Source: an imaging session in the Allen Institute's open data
# The picture sets the level: VIP interneurons in the visual cortex of a running mouse

VIP interneurons are usually described as the cortex's messengers of running and arousal, with only a loose interest in what the eye sees. In this patch of primary visual cortex, what the eye saw mattered a good deal. The mouse ran for most of an hour while eight photographs took turns flashing on a screen, and the best single predictor of VIP activity was which photograph was up. One of them held the population at about three times its usual level, through flashes and gaps alike, and 23 of 31 cells preferred it.

The level also depended on how the picture was seen. It crept upward when the same picture had been repeated for more than 20 seconds. On average it rose when the eye left its usual position and fell when the eye came back. The cells surged when a film began and were nearly silent by its second showing, although the mouse kept running. In an animal that was already moving, vision and its recent history counted for more than changes of speed, though most of the moment-to-moment activity remained unexplained.

## The circuit and the experiment

VIP cells, named for the vasoactive intestinal peptide they make, are inhibitory neurons that mainly inhibit other inhibitory neurons. Their chief targets are somatostatin cells, which restrain the dendrites of excitatory pyramidal cells. Active VIP cells therefore tend to loosen that restraint. Somatostatin cells inhibit VIP cells in return, so the two populations compete. In visual cortex, VIP cells favour weak, low-contrast stimuli and are suppressed by high contrast, while somatostatin cells have the complementary preference (Millman and colleagues, eLife 2020, PMC7591255). All of this comes from other work. Only VIP cells were visible here.

The recording comes from one female mouse, 173 days old, whose VIP cells made the calcium indicator GCaMP6f. A two-photon microscope imaged one plane in layer 2/3, 175 µm deep, 31 times a second for 75 minutes. Of the 31 profiles called cells below, 17 were clear cell bodies. The rest were dim bodies or clumps of processes. Activity is given as the percentage by which fluorescence exceeded its quiet baseline, averaged over cells, and differences are given in percentage points.

A picture appeared for a quarter of a second, followed by half a second of grey, and repeated until another replaced it. Such a series of repeats typically lasted 16 seconds. Licking just after a change earned water, and licking too early postponed the change. On 151 occasions a flash was omitted. Five minutes of blank screen came before and after the task, and ten showings of a 30-second film ended the session.

The mouse had been trained on other pictures and had met these eight in four earlier sessions, so they lay somewhere between new and familiar. It was an impatient performer, catching 80 of 153 changes while making 687 unrewarded bouts of licking. It ran for 90% of the task, slowing briefly to lick.

## One picture holds the population up

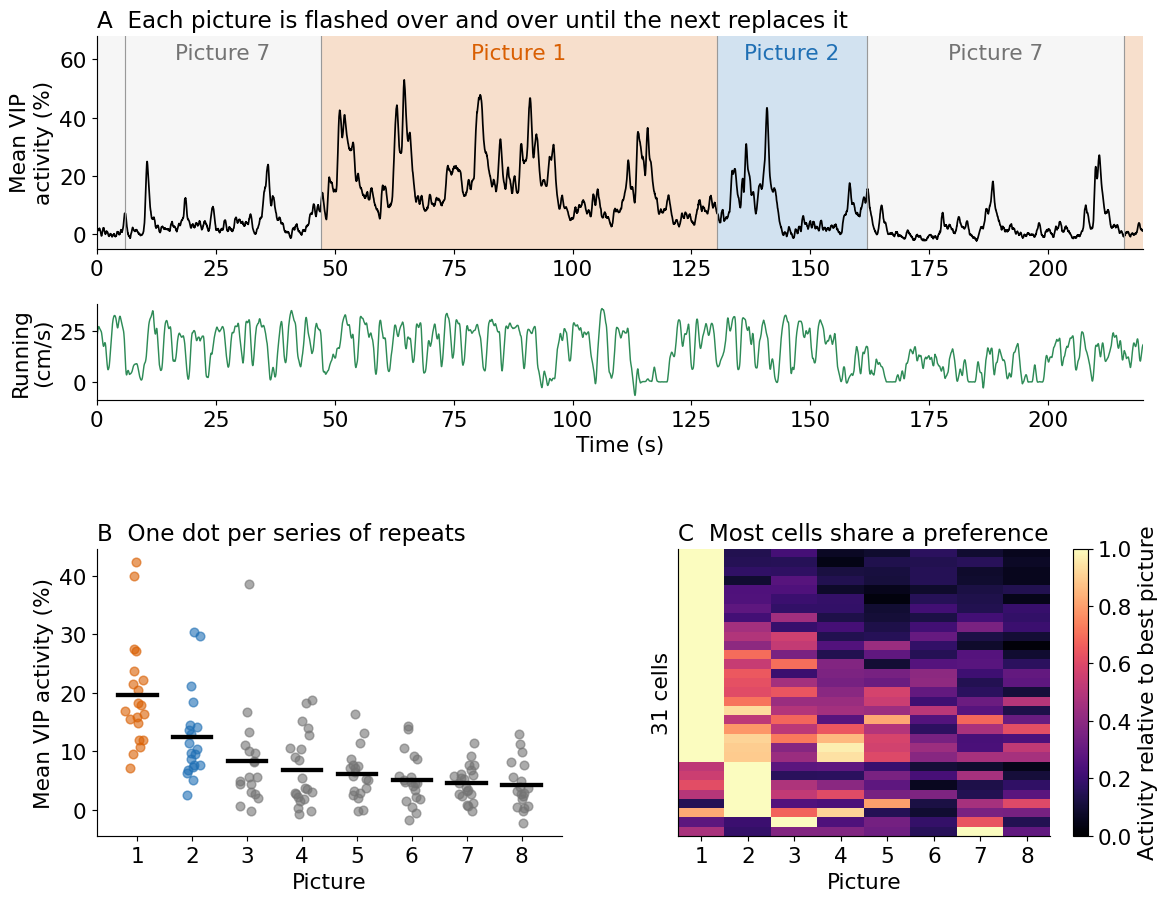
The pictures are numbered here by their effect. Once a series had settled, activity averaged 20% during picture 1, 12% during picture 2 and 6% during the other six. All 20 series of picture 1, scattered across the hour, lay above the median of the other series. The difference could persist for more than a minute, as in panel A. When picture 1 was replaced, activity fell halfway to its new level in about 0.65 seconds.

Every cell distinguished among the pictures more than shuffled series would allow. Twenty-three preferred picture 1 and six preferred picture 2. Among the clear cell bodies the counts were 11 and 5. The preference was repeatable: 21 cells chose picture 1 in both of two interleaved halves of the data.

Beneath this shared taste the cells differed enough to identify all eight pictures. Their pattern during one flash and its following gap named the picture correctly 60% of the time in held-out stretches of the session, where chance is 12.5%. Distinct calcium events alone managed about 25%, so much of the information lay in small, sustained differences. The last quarter second of grey did almost as well as the whole cycle, at 56%. Some of that persistence is the slow decay of calcium, so it does not prove that spiking holds a memory of the picture.

Behaviour did not explain the preference. The mouse ran at 19 cm/s during picture 1 and 20 cm/s during the others, with the same pupil size. Allowing for running, pupil, gaze, licking, brain motion and time in the session left the gap unchanged. Subtracting all the surrounding background fluorescence barely reduced it. From flash to flash, picture identity predicted 12% of the variance in population activity, while running, pupil and licking together predicted 4%, a share limited by how seldom the mouse rested. Running did matter, since activity was about 5% at rest and 9% on the run, but faster running added little above 15 cm/s. Picture 1 still gave 18% during the few pauses that fell within it.

The likely reason for a shared preference is that neighbouring cells look at the same part of the screen. My guess is that picture 1 puts weak contrast there, enough to excite VIP cells without recruiting the somatostatin cells that would silence them. The pictures were not available to check this, and another patch of cortex might well favour another picture.

## Most flashes act as a brake, and a missing flash releases it

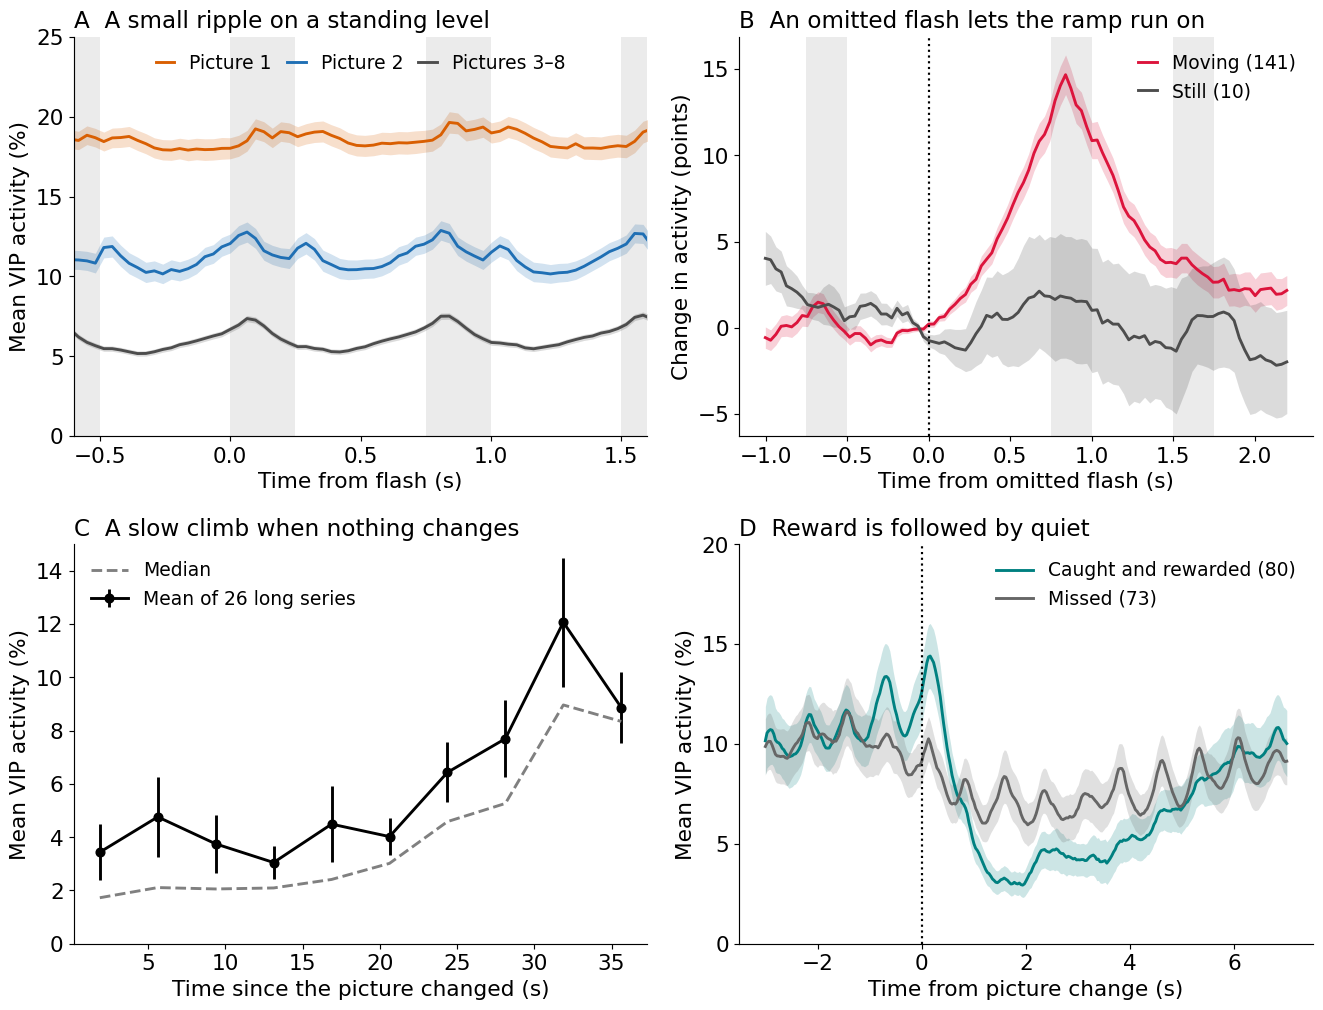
On top of the standing level rode a ripple of about 2 points (panel A; grey bars mark flashes, and bands show standard errors). Sixteen cells ramped up during the grey gap, and for most pictures the population turned downward about a tenth of a second after the flash began. When a flash was omitted the ramp carried on (panel B). It departed from the normal cycle 0.2 seconds after the flash was due and peaked 14 points higher, just after the next real flash arrived. Twenty-nine cells took part. Running and pupil hardly changed during the rise.

Earlier work in this task found that VIP cells are driven by novel pictures, whereas with familiar pictures they are suppressed and ramp during omissions (Garrett and colleagues, eLife 2020, PMC7043888). By their fifth session these pictures mostly produced the familiar pattern, but it varied from picture to picture. Picture 4 pushed 21 cells down and one up. Picture 1 pushed four down and eight up. In all, 15 cells were excited by at least one picture.

The omission ramp may be weaker at rest. Averaged over its last third of a second, it measured 11 points when the mouse was moving, whatever the speed, and under 2 points on the ten occasions when it was still. Those ten ranged from a fall of 15 points to a rise of 26, so the difference is uncertain. The ramp also doubled between the first 20 minutes and the rest of the hour, from 6 to 12 points. That was part of a general rise, with mean activity going from 6% in the first ten minutes to 10% in the last ten. Running did not increase, but the pupil slowly widened, so a change of state is plausible, as is a slow shift of focus.

The simplest mechanism for the ramp is a steady excitatory drive, perhaps strengthened by locomotion, which each flash interrupts by recruiting inhibition. No prediction of the missing flash is needed, and electrical recordings from visual cortex in this task likewise show firing that ramps straight through omissions (Science Advances 2025, PMC12094227). One result does not fit neatly. Picture 4 produced the steepest ordinary ramp but the smallest omission ramp, 4.5 points against 16 for pictures 2 and 5. The omission ramp is therefore not just the ordinary ramp extended at the same slope.

## The cells climb when nothing changes

Because the mouse's early licks kept postponing changes, 26 series lasted 37 seconds or more, all but three of them showing pictures 3 to 8. They exposed a slow process that short series hide (panel C). Activity stayed low for about 20 seconds and then climbed, from 3.7% between 8 and 20 seconds to 9.3% between 25 and 37 seconds. In these windows, chosen to fit the average curve, it rose in nearly every series and reliably in 28 cells. With shorter series included and earlier windows, about two thirds of 43 series rose. The long series began about 2 points quieter than others of the same picture, but across all series late repeats still stood about 4 points above early ones.

Running rose by less than 2 cm/s over the same interval, pupil width by less than 1%, and licking declined. More than four fifths of the climb remained after allowing for behaviour, gaze and picture. It also occurred in all five long series that began without a reward, so it was not simply recovery from drinking.

Under sustained high-contrast stimulation, VIP cells are known to sensitize while most somatostatin cells weaken (Nature Communications 2022, PMC8873261). A similar shift in their competition could operate here, with each repeat applying the brake a little less firmly. That published effect takes several seconds, however, and this one takes tens. A new picture should also restore the brake, yet activity did not fall consistently when the long series ended. A growing expectation of change remains a possible alternative.

## Reward is followed by quiet

Reward activates most VIP cells across the cortex in mice learning an auditory task (Szadai and colleagues, eLife 2022, PMC9683790). Here it activated none detectably. A caught change produced a blip of about 2 points, which peaked before the water arrived. Activity then dropped from 11% beforehand to 4% between 1.5 and 3 seconds afterwards (panel D). Twenty-eight cells fell reliably. Part of this is a return from a high starting level, since activity also fell from 10% to 7% after missed changes, and from 14% to 8% on 15 trials in which the picture stayed the same and the mouse rightly held back. Only rewarded changes took it far below the task average of 8%.

The mouse braked from 20 to 4 cm/s to drink, but stopping alone did not explain the quiet. In 20 similar stops away from any change, activity stayed at about 10%. It did dip after unrewarded licks, so my guess is that licking and drinking withdraw some of the cells' drive, which could mask a small reward signal in this well-practised animal. Activity just before a change did not reliably separate catches from misses. Nor did a larger omission ramp make the mouse more likely to lick at the next flash, although omissions themselves doubled such false licks, from 19% to 42%.

## Looking away raises activity, and looking back lowers it

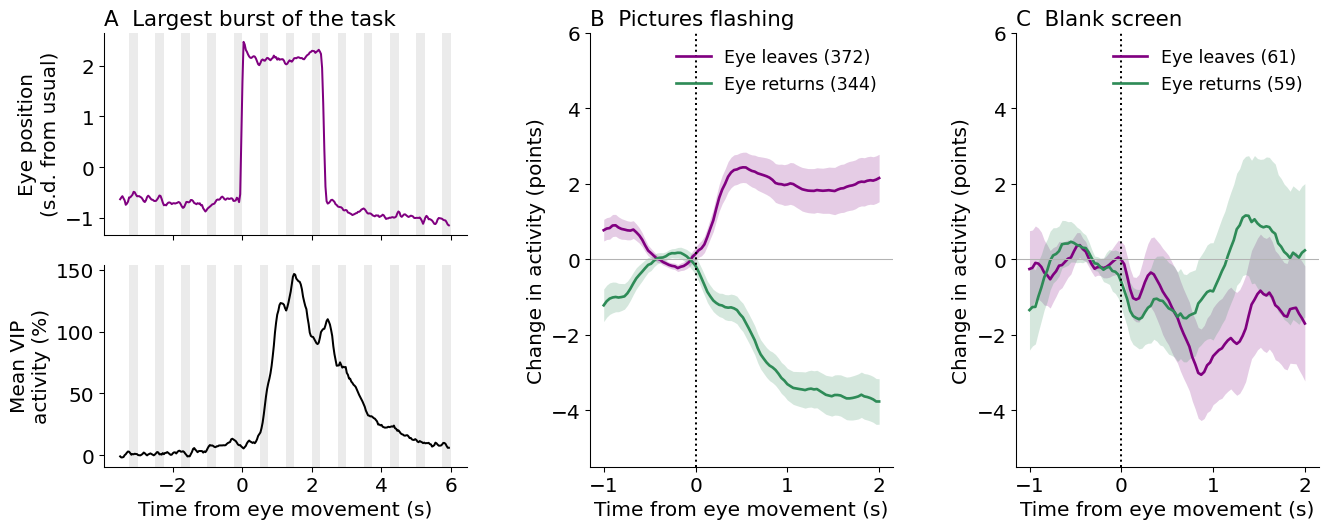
The eye had a usual horizontal position, and it jumped about 15 times a minute during the task. After 372 jumps away from that position, VIP activity rose by 2.2 points within about a second. After 344 jumps back, it fell by 2.5 points (panel B). The rise was firm only for the more common direction, and those jumps tended to come as the mouse braked. Even so, the contrast between leaving and returning held in both halves of the hour, and about two thirds of it survived allowance for running, licking, pupil and prior activity. On the blank screen, leaving and returning did not differ (panel C), though there were too few movements to be sure.

The largest burst of the whole task accompanied an excursion in the rarer direction (panel A). The eye jumped further to that side than it was for 99.9% of the hour, and stayed for 2.3 seconds. The cells did little until the next flash, half a second later. Then 30 of the 31 surged, and mean activity passed 140%. No change, omission or reward had occurred. The timing suggests a response to the displaced picture, but the next 14 largest jumps to that side raised activity by only 9 points on average, so gaze alone does not account for its size.

The effect of a glance depended on the picture. Jumps in the common direction raised activity by about 6 points during picture 2 and 4 points during picture 3, but by 1 point or less during pictures 4 to 7. An eye movement slides a different part of the picture over the cells' receptive fields, and the simplest reading is that the new part suits them better in some pictures than in others. Why the usual view should tend to be the less effective one is unknown. One guess is that suppression acquired with familiarity is tied to that view. A brief arousal signal accompanying outward glances could also contribute.

## Activity comes in shared bursts

Single cells produced distinct calcium events sparsely, at a median of about 4 a minute, with a range from under 1 to 36. These events probably reflect bouts of spikes, with weaker firing going undetected. They were concentrated in time: the busiest 5% of flash cycles held 48% of all event activity.

Mean activity surged above 40% in 68 separate bursts during the task. A typical burst lasted 1.5 seconds and strongly engaged 19 cells, compared with fewer than two at an average moment. Sliding the cells' records against one another in time abolished such bursts entirely. Eighteen of them peaked just after an omission, in windows covering only 4% of the task, but most had no such trigger. On average the pupil did not widen with them.

From flash to flash, the median correlation between two cells was 0.45, and it was still 0.40 once picture, omissions and measured behaviour were accounted for. Among clear cell bodies, with all background fluorescence subtracted, it was 0.36. Nearer cells were more alike. The population thus shares a strong influence that the screen and the measured behaviour do not reveal. Common input could supply it. So could the competition with somatostatin cells, because VIP cells that gain the upper hand suppress their own source of inhibition, which should amplify small pushes into collective bursts.

## The end of the task releases the cells, and a repeated film shuts them down

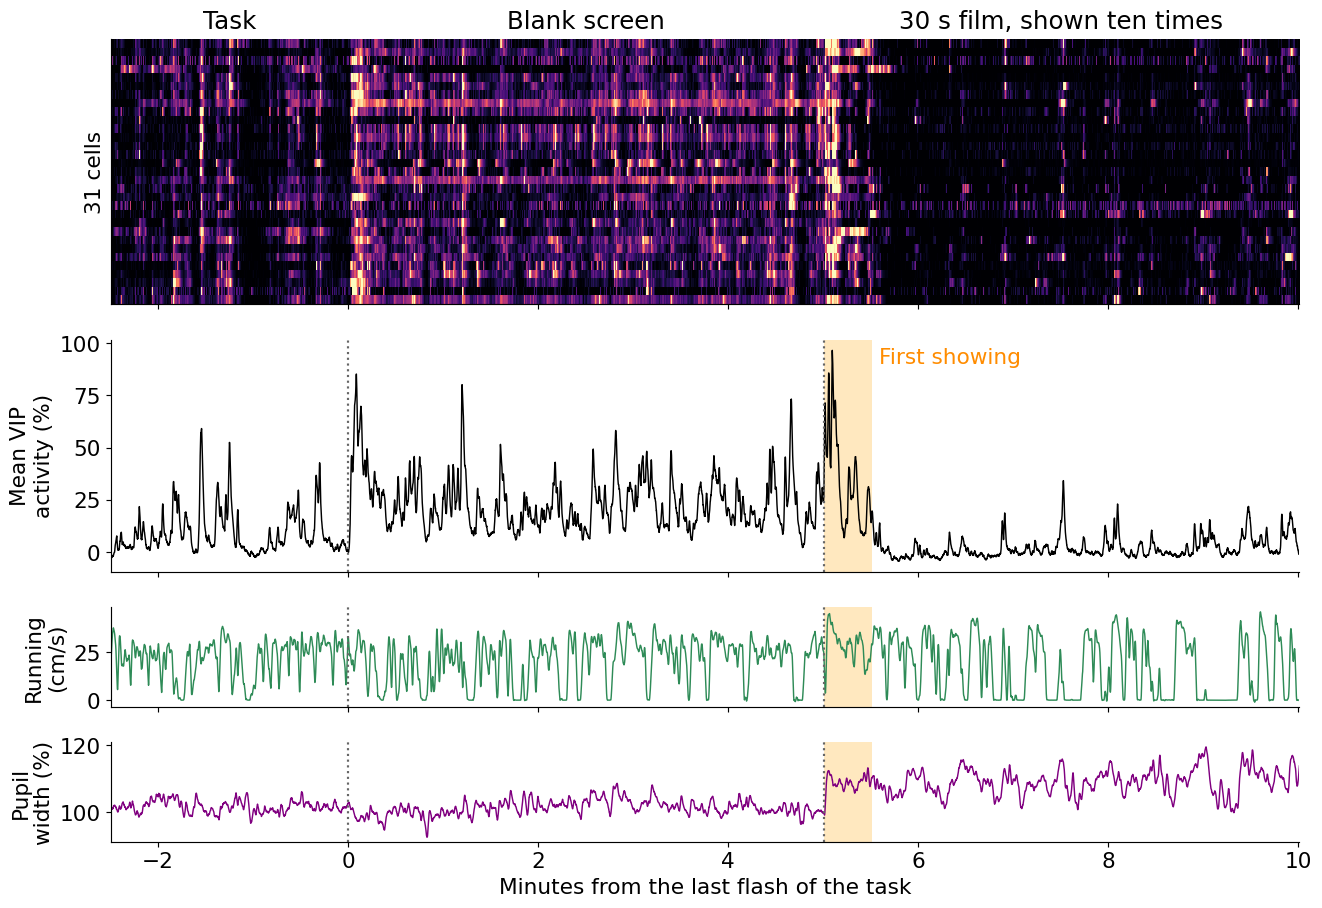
When the flashes stopped for good, all 31 cells rose (top panel; brighter means more active). Measured against the baseline at the end of the task, mean activity went from 2.5% in the last ten seconds to 53% in the next ten, a larger step than any during the task. It then averaged 24% over five minutes of blank screen, against 10% in the last five minutes of flashes. Running speed was 20 cm/s in both periods, and the pupil was unchanged. The start of the task showed the same effect in reverse. Against the baseline of that period, activity fell from 12% on the opening blank screen to 6% in the first five minutes of flashes. At both ends of the hour, then, the flashes held the cells to roughly half their blank-screen level, although both levels rose in between. The release looks like the omission response on a long time scale.

The film's first showing averaged 34%, somewhat above the blank screen before it, and the other nine averaged 2%. Thirty cells were more active on the first showing than on any other. The opening ten seconds gave 60% the first time, 5% the second time and roughly zero the third. Over those same seconds the mouse ran at 33, 28 and 29 cm/s, and its pupil width differed by less than 1%. Within half a minute the same frames, in much the same bodily state, met a nearly silent population. What remained was weakly but reliably tied to particular moments of the film in 26 cells.

The first showing was also the moment when five minutes of blank screen ended, so the surge may mark a change of scene or carry over from the active blank period. The film routinely closes these sessions and was probably not new to the mouse. The later quiet probably reflects continuous stimulation leaving no gaps in which the cells can recover, and it held whether the mouse ran or stood. The pupil was about 9% wider during the film, which may reflect a dimmer screen rather than arousal. The cells had not simply faded: when the film ended they leapt to about 75% for the last 17 seconds of the recording, when screen and behaviour were no longer logged.

## What this patch of cortex suggests

In this one session, running raised VIP activity, but what was on the screen predicted more of it. The cells were quietest under a repeating film, after a reward, or early in a series of most of the pictures. They became active for one particular picture, for a gap, for an overlong wait, for some shifts of view and for a change of scene. Even so, everything measured predicted only a quarter of their flash-to-flash variance.

If these cells inhibit somatostatin cells as they do elsewhere, the local pyramidal dendrites were under different degrees of restraint depending on which photograph was showing and how long it had been repeating. That consequence is an inference. Testing it would take a recording of somatostatin cells alongside VIP cells, with the pictures deliberately shifted across their receptive fields.

